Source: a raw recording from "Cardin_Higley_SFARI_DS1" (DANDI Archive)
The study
MeCP2 regulates gene expression; its loss causes Rett syndrome and its excess MECP2 duplication syndrome. The authors imaged the neocortex of awake, head-fixed control, MeCP2 knock-down and MeCP2 overexpression mice to compare large-scale activity.

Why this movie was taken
It is one of many recordings in that comparison, not chosen for what it shows. Female mouse 405, CRISPR MeCP2 overexpression group; no stimulus is listed. Both hemispheres are seen from above. Left: GCaMP fluorescence, brighter with pooled neural activity, blood-flow corrected by the authors. Right: dF/F against each pixel's mean in this clip, black -2.7%, white +3.5%, so grey levels are relative to this minute only. Each pixel pools many cells. Midline and rear-vein changes are likely residual blood signal; mottling is noise. The clip covers 0 to 59.7 s in 200 frames, 0.3 s apart, each averaging three raw 10 Hz frames; it is subsampled, enlarged and, on the right, smoothed. Motion and bleaching were not corrected by the clip's makers. Scale and orientation are not recorded. The wheel is still until about 42 s, then running is recorded, reaching 45 cm/s in the last 2 s; face-movement values are mostly below 20 before and 23 to 36 after.

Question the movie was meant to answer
How does activity across the neocortex vary over this minute, and does it differ between rest and running?

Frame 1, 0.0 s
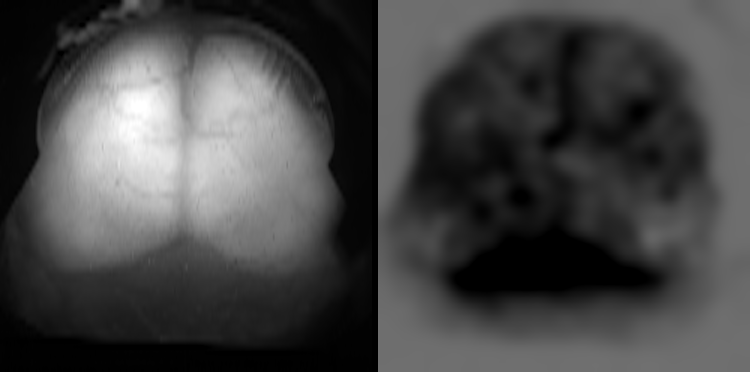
The dorsal neocortex of an awake mouse fills the view, its two hemispheres separated by the midline sinus and crossed by surface vessels. GCaMP brightens when spikes and synaptic input raise calcium, so each pixel sums many cell bodies and much neuropil, mostly from the upper layers. In other mouse work, long-range cortical and callosal connections, thalamic input, and acetylcholine and noradrenaline from below make this activity rise and fall over broad, often bilateral areas, and running or facial movement usually shifts the whole pattern. MeCP2 tunes the expression of many neuronal genes, so its excess could alter this coordination, but one overexpressing mouse without a control cannot show that.

The mouse is now still, and its cortex sits in a low-activity phase: most of both hemispheres lies roughly 1 to 2% below this minute's own mean, while the posterolateral cortex on one side is nearer its mean. Low here is relative; the tissue is not silent, and the bright raw fluorescence mainly reflects indicator level and illumination. The deepest deficit lies behind the hemispheres, around the rear veins and tissue beyond cortex, and is probably residual blood signal. A slow drift in baseline could also contribute to the cortical deficit, which later frames can test.

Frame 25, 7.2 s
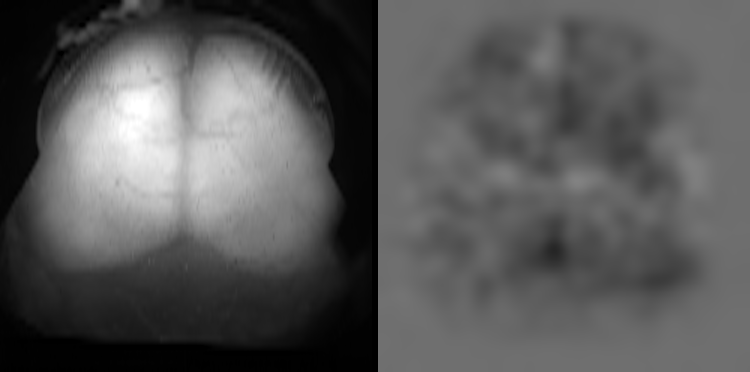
The resting cortex moves in and out of its low phase within seconds, with no running to drive it. The low first deepens, to about 2% below the mean at 0.9 s, together with the midline sinus and rear veins. It eases by about 2 s and returns by 3.3 to 3.6 s, most deeply in medial and posterior cortex while frontal cortex stays closer to its mean. Another low holds from 5.1 to 6.3 s, and most cortex now lies only slightly below its mean. This back-and-forth means that a slow baseline drift alone cannot explain the opening deficit.

Such broad, bilateral swings fit shared ongoing activity, probably paced by thalamic and neuromodulatory input and linked across the callosum. However, the rear veins are dark in every one of these lows, so part of the swing may be residual blood signal; the surface vessels hold their positions, which makes sideways brain movement a poor explanation. The cortex does part from the veins once: at 4.2 to 4.5 s medial posterior cortex on both sides rises to about 0.5% above its mean while the rear veins stay more than 2% below theirs. That is more plausibly a brief neural event, perhaps in retrosplenial or neighbouring cortex. Faint paired patches beside the midline now reach about the mean, but they barely exceed the mottling.

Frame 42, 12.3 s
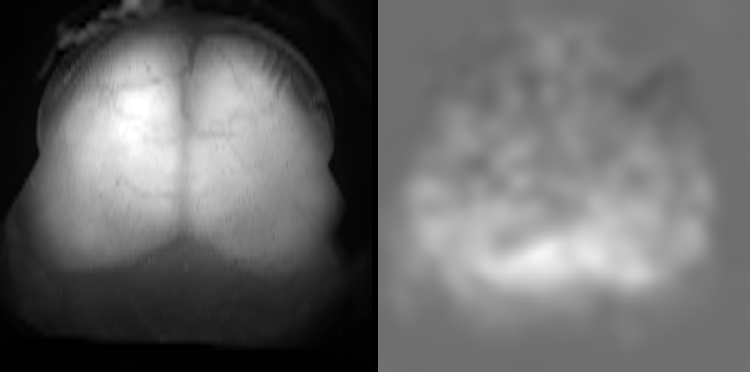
The resting cortex now shifts activity between front and back instead of simply rising and falling as a whole. At 7.8 to 8.1 s frontal and anterolateral cortex of both hemispheres rises above its mean, strongest at about 2% in a compact patch in one hemisphere, probably sensorimotor cortex, with only a weak counterpart opposite. That patch has largely faded by 9.0 s, so it was a brief local burst, perhaps from a small movement the wheel cannot register.

Both hemispheres then sink to a low at 10.5 to 10.8 s, deepest, at about 2.6% below the mean, in a central patch of the other hemisphere. Posterior cortex recovers first, by 11.4 s, while frontal cortex lags. At 11.7 to 12.0 s posterolateral cortex of both hemispheres stands about 1.5 to 2% above its mean, while frontal cortex is still low, the midline between the two territories has fallen back to its mean and the rear veins are less raised than the cortex. Paired activation of visual areas is therefore plausible, probably through shared thalamic or callosal input. Only at 12.3 s does the brightest signal jump to the rear cortical margin and veins, near 3%, so residual blood signal probably adds to that last step rather than to the start of the rise.

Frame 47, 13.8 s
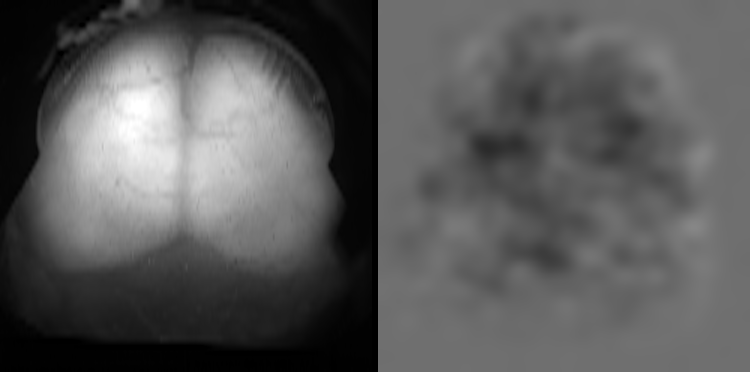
The resting cortex gives up its posterior rise and slides into another shared low, this time led by the front. The posterior excess weakens over about 0.9 s and is nearly gone at 13.5 s, while frontal cortex sits near its mean. Anterolateral cortex of one hemisphere slips first, by 13.2 s, central cortex follows on both sides by 13.5 s, and at 13.8 s the low reaches medial and posterior cortex.

The deepest deficits, roughly 1 to 1.5%, now lie in two approximately mirror-image patches, probably in sensorimotor cortex, which fits a loss of shared thalamic or callosal drive on both sides. Because GCaMP signal outlasts the spikes, firing probably dropped somewhat before these dips appear. The rear midline veins are about 1% low at the same time, far less than in the first lows but not unaffected, so residual blood signal could still contribute. The central patches stand apart from the veins, with less depressed cortex between, which favours a neural part. With no wheel movement, these front-to-back shifts recur at rest every few seconds.

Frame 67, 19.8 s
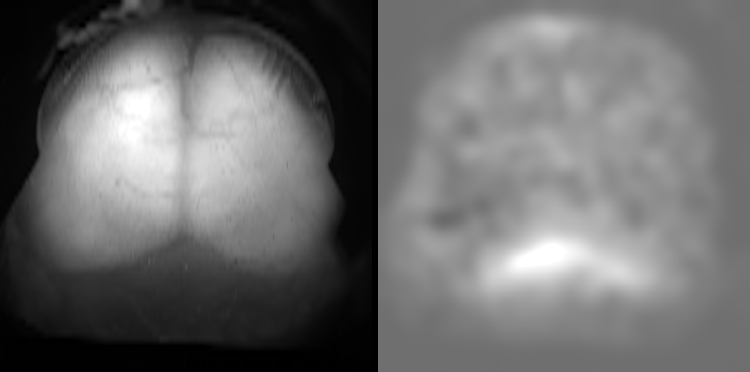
The resting cortex again splits front from back. The shared low lasts to 15.0 s, breaks at 15.3 s when two mirror-image frontal patches beside the midline and lateral areas rise to about 1 to 1.7% above their means, and returns briefly at 15.9 s. Frontal cortex then rises again by 16.8 s while lateral patches stay low. From 16.8 to 18.3 s the rise is concentrated in an elongated frontal strip of one hemisphere, reaching nearly 2%, with a weaker counterpart opposite and a low just behind. This is probably a motor-cortex activation, perhaps linked to a small movement or its planning without running. It has largely faded by 18.9 s, when both hemispheres are low.

Within 0.9 s most of the cortex then returns to roughly 1% above its mean, but the rear margin swings from among the darkest tissue to about 3.5%. Because that band follows the rear veins and cortical edge, residual blood signal probably dominates it and may lift the rest. The surface vessels do not shift, so sideways brain movement could account for only a small fraction of it.

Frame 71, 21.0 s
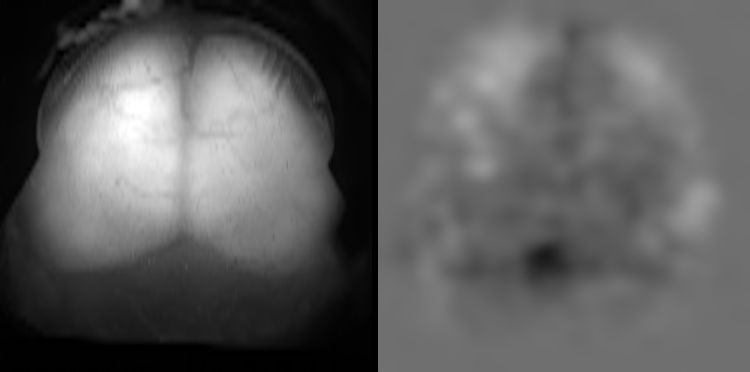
The resting cortex keeps its raised activity for about a second, moves it outward, then loses it in the middle. The rear-margin excess vanishes within 0.3 s, faster than a neural GCaMP signal usually decays, which strengthens the case for blood signal or movement there. Most cortex nevertheless stays slightly above its mean, so that artifact cannot account for the whole rise.

At 20.4 s two roughly matched central patches, one per hemisphere, reach about 2%, probably sensorimotor areas recruited together through callosal or shared thalamic input. By 20.7 s they have weakened, while frontal and lateral cortex brightens on both sides. At 21.0 s medial and posterior cortex drops below its mean, but anterolateral cortex of both hemispheres and a lateral patch in one remain near 1% above. This may reflect face or whisker activity, though no matched movement is shown. The simultaneous dark spot at the rear veins means that residual blood signal or motion may deepen the posterior drop.

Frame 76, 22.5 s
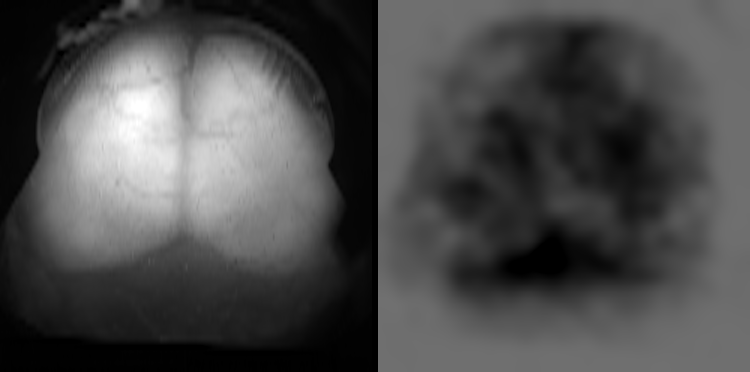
The resting cortex drops into another shared low in two steps, with the anterolateral areas letting go last. Medial and posterior cortex falls to about 1% below its mean by 21.3 s, together with the midline and rear veins, so residual blood signal or movement probably adds to that quick first drop. Anterolateral cortex of both hemispheres holds slightly above its mean through 21.3 s and has slipped below it by 22.2 s, perhaps as a brief face- or whisker-related drive ends.

After a slight, partial easing at 21.9 s, central cortex deepens on both sides to about 2% below its mean at 22.5 s, probably in sensorimotor areas near the patches that were high at 20.4 s. Medial posterior cortex, right in front of the very dark rear veins, stays less depressed, so signal spreading from those veins explains the central dips poorly. Withdrawal of shared thalamic or callosal input fits better; synaptic inhibition is possible but not resolved here.

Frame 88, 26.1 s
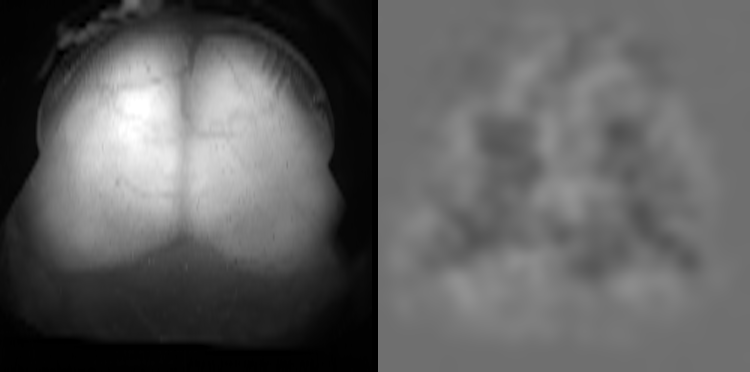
The resting cortex climbs out of its low unevenly, with frontal and anterolateral areas recovering before the central ones. The low deepens at 23.1 s, eases at 23.7 s and returns at 24.3 s. That second dip also darkens the midline and rear veins strongly, so residual blood signal or movement probably contributes much of it.

By 25.5 s frontal cortex on both sides rises slightly above its mean, and a compact lateral patch in one hemisphere reaches about 2%, with a weaker counterpart opposite. The rear veins are still dark then, so a uniform blood or motion signal explains this rise poorly; brief face- or whisker-related activity is a plausible guess. The patch has faded by 26.1 s, when most cortex is near its mean and medial posterior cortex slightly above.

Two matched central patches remain mildly low even after the rear veins recover, which supports a bilateral drop in sensorimotor drive that outlasts the vascular signal.

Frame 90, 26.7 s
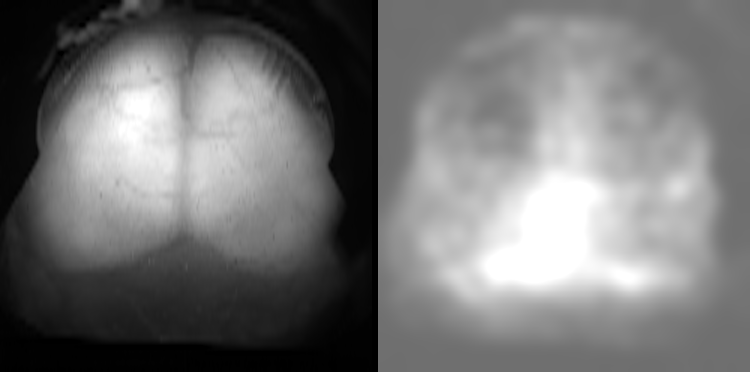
The resting cortex shows its strongest rise so far, led by medial posterior cortex beside the midline. From near its mean at 26.1 s, this territory climbs to about 2% at 26.4 s together with the rear margin, and by 26.7 s both reach the 3.5% display limit, so the true peak is hidden. Posterolateral cortex follows to about 2% and frontal cortex to less than 1%. The two central patches that were low at 26.1 s now separate: one reaches only about 0.8%, the other about 1.5%.

The bright territory is much wider than the midline sinus and extends into both hemispheres, so a burst in retrosplenial cortex, probably with neighbouring medial visual areas, is plausible, and the 0.6 s rise suits GCaMP. However, the excess is continuous across the sinus and along the rear veins, and the outer rim brightens too, so residual blood signal probably contributes. How fast it decays may help separate these. The wheel is still, so running does not explain it, but face movement is somewhat higher in these two seconds than just before (14 against 8), so a small movement may accompany the rise.

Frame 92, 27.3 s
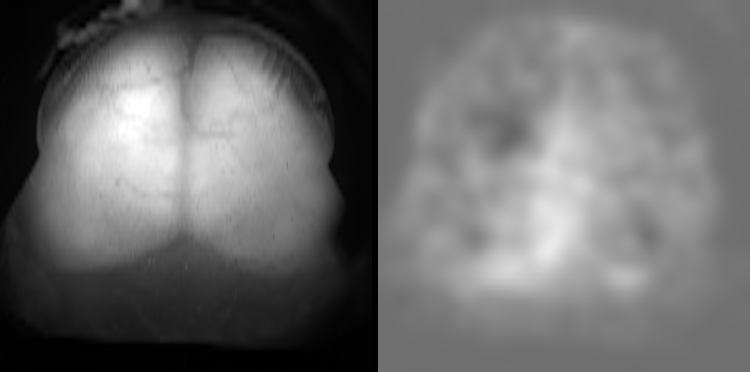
The resting cortex lets go of its medial posterior rise gradually over about 0.6 s. By 27.0 s, medial cortex on both sides of the midline has mostly fallen back below the display limit but is still clearly raised; one rear margin stays saturated. By 27.3 s the peak is about 2.5% along the midline, but the excess still forms a broad hump: neighbouring cortex on both sides holds about 1.5 to 2%, and more lateral cortex about 1%. A thin sinus alone would not give so wide a shape, so a neural part in retrosplenial and neighbouring cortex remains plausible, and this pace could fit GCaMP decay, although the clipped peak prevents a real measure. The rear margin still stands above the tissue beside it, so residual blood signal there is likely as well, and scattered light would broaden either source.

The central sensorimotor patch of one hemisphere has slipped to about its mean, whereas its former partner stays about 1.4% above, so the two patches have probably uncoupled for now.

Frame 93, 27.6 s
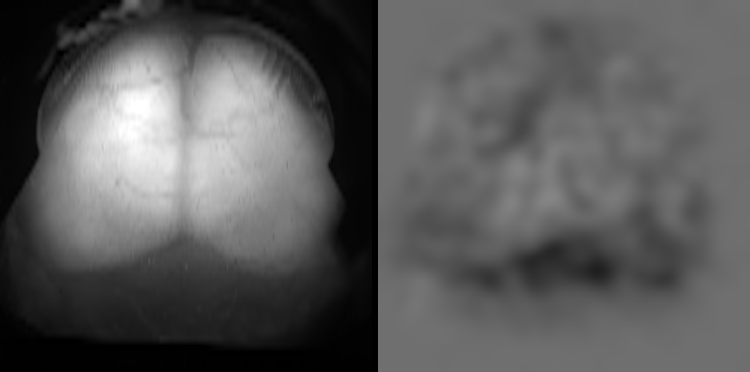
The resting cortex ends its raised phase abruptly: within 0.3 s most of both hemispheres drops from about 1% above its mean to around or slightly below it. The rear margin swings much further, from as much as 2 to 3% above its mean to about 2% below in places, and is now the darkest tissue. GCaMP unbinding calcium could not normally produce so fast a reversal along the rear veins, so residual blood signal probably dominates there. Because the surface vessels stay in place, a sideways brain movement is unlikely; a rapid change in venous filling with breathing, heartbeat or a body movement is a guess that would suit this speed better than slow vessel dilation. The medial posterior excess loses about 2% in the same step, which means that the retrosplenial burst I proposed at 26.7 s was at most part of that signal.

Medial cortex just ahead of the rear veins still sits near or slightly above its mean, so a small neural remnant could persist, though it barely exceeds the mottling. The central patch of one hemisphere is mildly low, almost 1% below its mean, without a clear matching dip opposite, consistent with a local, one-sided reduction in sensorimotor activity.

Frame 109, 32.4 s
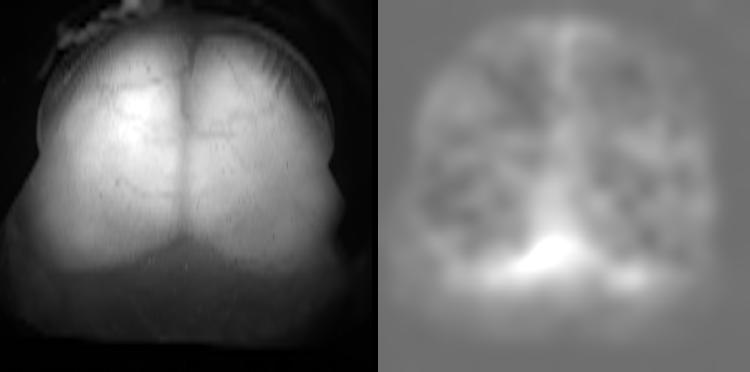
The resting cortex sinks into one of its deepest shared lows, and it recovers unevenly. Both hemispheres are already down together by 27.9 to 28.2 s, more than 1% below their mean, ease at 28.5 s and sink again by 29.1 s. At 30.0 s the low is deepest in two mirror-image patches more than 2% below their mean, and at 30.3 s the midline sinus darkens strongly with the cortex. The patch in one hemisphere then recovers to about 1% below its mean by 30.9 s, while its partner stays nearly 2% low through 31.5 s. The rear veins lighten by 31.2 s while this compact patch persists, so blood signal there explains it poorly. A shared drop in sensorimotor drive, followed by uneven recovery in the two hemispheres, is more plausible.

By 32.4 s most cortex is up to about 1% above its mean and the persistent patch has gone. However, the strongest excess traces the midline sinus and saturates at the rear veins, so residual blood signal probably dominates this rise. Running cannot explain it, since the wheel is still.

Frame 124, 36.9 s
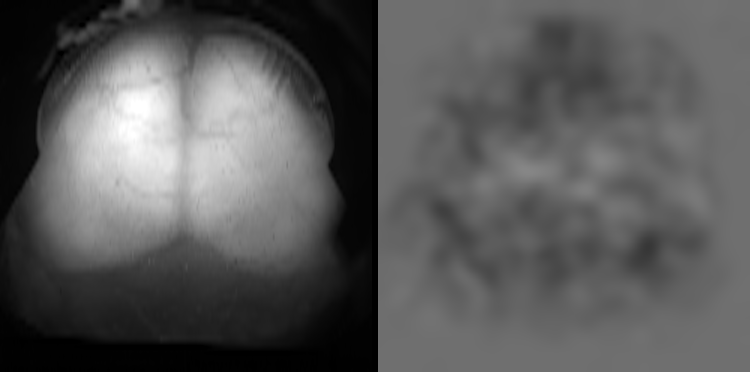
The resting cortex now produces a posterior rise that starts within the cortex and ends at the veins. The excess at the midline and rear veins mostly weakens by 33.0 s, and central cortex then settles at or slightly below its mean on both sides while frontal and lateral cortex stays mildly raised. The rear margin brightens again at 33.9 s as neighbouring cortex stays low, so that signal does not simply track cortical activity.

By 35.4 s posterolateral cortex of both hemispheres, near its mean at 34.8 s, has risen to about 1.5 to 2% above it, and by 36.0 s the rise has moved to medial posterior cortex, at about 2%, while frontal cortex stays near its mean. Because the rise starts as paired patches with the rear veins less raised than the cortex, recruitment of visual and then retrosplenial or parietal areas is plausible. At 36.3 s, however, the rear midline jumps to the display limit as medial cortex stays near 2% and the posterolateral patches weaken, so residual blood signal probably dominates that final stage. The whole excess drops by 36.6 s, and by 36.9 s most cortex is slightly below its mean. The wheel is still, so running does not explain this cycle, although face movement has been higher since about 32 s.

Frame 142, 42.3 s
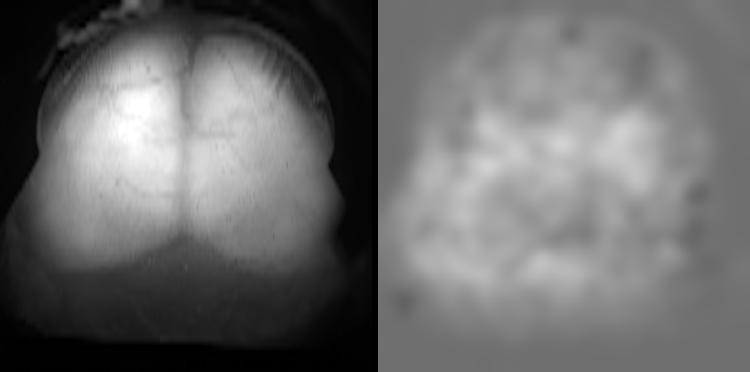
The cortex passes through another deep low, then climbs into a broad, bilateral rise just as the wheel begins to move. Medial and posterior cortex sinks by 37.8 s and is lowest at 38.1 to 38.7 s, when the rear margin falls past the display limit; residual blood signal probably exaggerates that part. At 39.0 to 39.6 s frontal and anterolateral cortex on both sides rises about 1 to 1.5% above its mean while central cortex stays nearly 2% low. This paired frontal activity is gone at 39.9 s, when the midline and rear sink again, so it is a brief burst rather than the start of a steady front-first recovery.

The rear margin overshoots at 40.5 s, and from 40.8 to 41.7 s most cortex sits about 0.5% above its mean, before forward running appears in the record; the wheel's two-second averages cannot time the onset exactly. In other mice, widefield calcium activity rises over most of the cortex except the most anterior motor areas as self-initiated walking approaches (PMC10120783), but this cortex has made similar swings at rest. By 42.3 s two matched central patches exceed 2% while frontal cortex is less raised, probably limb or trunk sensorimotor cortex engaged as stepping begins. These patches stand clear of the rear veins, so blood signal there explains them poorly.

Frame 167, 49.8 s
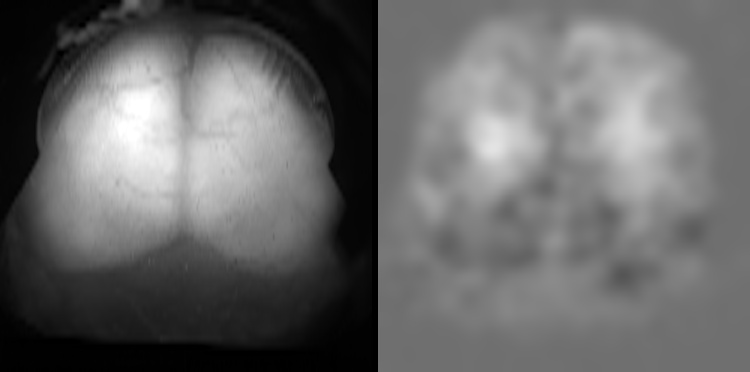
As running begins, the cortex rises above its resting range and keeps a matched pair of central areas engaged. The onset is the first peak: at 42.6 s the cortex averages about 2.2% above its mean and the central areas about 3%. At 42.9 s the rear veins have already fallen back to their mean while the central pair stays above 2%, so blood signal at those veins explains the onset poorly. In other mice, widefield calcium activity also rises cortex-wide at locomotion onset, and somatosensory areas stay the most active during steady walking (PMC10120783).

Similar broad peaks return at 44.4 to 44.7 s and 46.5 s. The rear veins saturate and the midline brightens in both, so residual blood signal probably adds to these; calcium-insensitive GFP also brightens at running onset in other work (PMC12119086). Between peaks, at 43.5 and 47.4 s, frontal and some lateral cortex falls to or below its mean, but both central areas stay above theirs throughout. This fits sensorimotor recruitment by limb movement and its feedback.

At 49.8 s the vein excess is gone, the central patches reach about 2 to 3%, frontal cortex is raised by about 1% and medial posterior cortex is back near its mean. This is the clearest running-period pattern so far, though similar splits occurred at rest.

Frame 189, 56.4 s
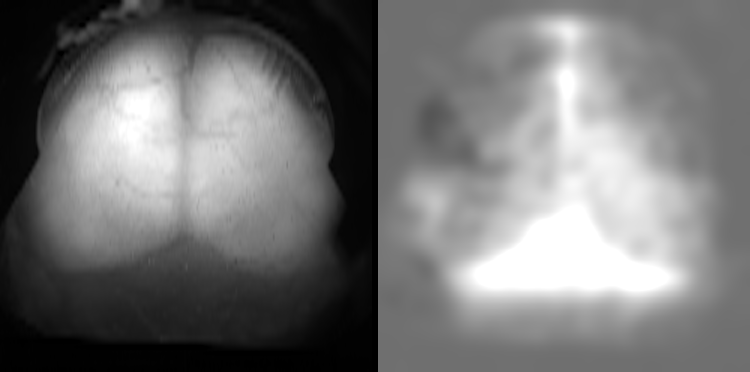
As running continues, the cortex keeps both central areas above their mean, but the matched pair becomes unequal. From 51.0 s one central area averages about 1.8% and its partner about 1.1%, with shared surges at 52.2 and 53.4 s, so sensorimotor drive stays raised but leans to one side. Unequal limb use or posture is a possible cause that nothing here records. At 54.3 s anterolateral cortex of the weaker side falls roughly 1% below its mean in places, and it is low again at 56.1 s. Running therefore does not raise all areas at every moment, and most of the cortex is now less raised than in the first seconds of running.

The rear veins then show their most extensive excess of the minute so far, in repeated surges: the rear midline saturates at 55.2 to 55.5 s, falls back to about 1% by 56.1 s, and at 56.4 s the whole rear margin saturates, with a bright line along the midline sinus. This venous layout and the rapid jump point to residual blood signal; the surface vessels do not shift sideways, so movement in that plane is unlikely. The broader 2 to 3% rise in posterior and central cortex, stronger in one hemisphere, could include running-related visual or sensorimotor activity, but spread from the vessels cannot be separated from it.

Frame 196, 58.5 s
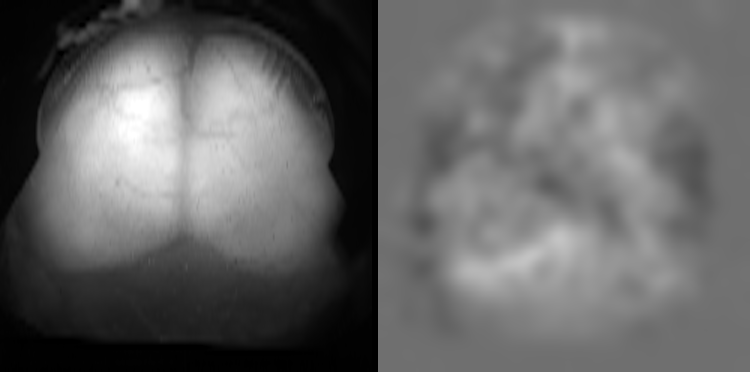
The running cortex loses part of its venous excess and then produces a strong, one-sided sensorimotor burst. Between 56.4 and 56.7 s the midline line collapses from the display limit to about 1% and the rear margin shrinks to about 2 to 3%, before surging again at 57.0 s. These changes are too fast for GCaMP decay, so blood signal probably dominates there. Posterior and central cortex of the stronger hemisphere stays about 2% above its mean, which makes a neural part of that rise more likely.

An oblique strip in that hemisphere, running from medial frontal to central cortex, builds over 57.0 to 57.3 s and reaches the display limit at 57.6 s without a matching strip opposite. It fades in place over about 0.9 s, as a GCaMP signal could, and it stays bright at 57.3 and 57.9 s when the rear veins are much weaker. Motor and limb areas were probably recruited. The strip peaks while wheel speed averages only 15 cm/s (56 to 58 s) and face movement is at its highest, and it fades as running speeds up, so top speed did not drive it; a change of gait, posture or facial movement is a guess. By 58.5 s most cortex is near or slightly above its mean, while lateral cortex on both sides is low in places.

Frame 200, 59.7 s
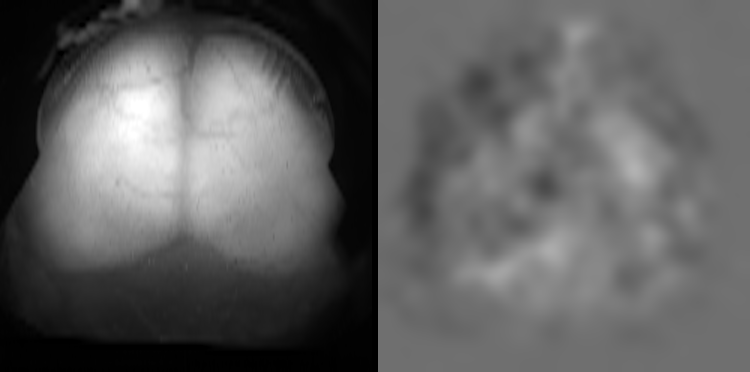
The running cortex re-engages both central areas, then keeps the activity mainly on one side. By 59.1 s oblique strips about 1% above their mean flank the midline in roughly matching positions. They persist at 59.4 s, and by 59.7 s one remains as a clear patch near 1.5% while its partner is faint. Limb and trunk sensorimotor areas are probably recruited again, with unequal drive. Anterolateral cortex of the weaker side falls about 1% below its mean.

The rear margin surges to about 3% by 59.4 s and loses more than half of it within 0.3 s, again probably blood signal, while the stronger central patch survives. A small, stationary, one-sided low beside the midline may be a vessel rather than a cortical area.

Over this minute, large swings occur in both states, but they ride on different levels: the cortex as a whole averages about 0.5% below its mean at rest and 1% above it while running, and the step is largest in the central areas and smallest in frontal cortex. Running is fastest in these last two seconds, yet the cortex is at its lowest running level. In other mice, calcium signal during steady walking also falls as speed rises (PMC10120783). One running period and vascular signals limit the comparison, and no MeCP2 effect can be inferred.

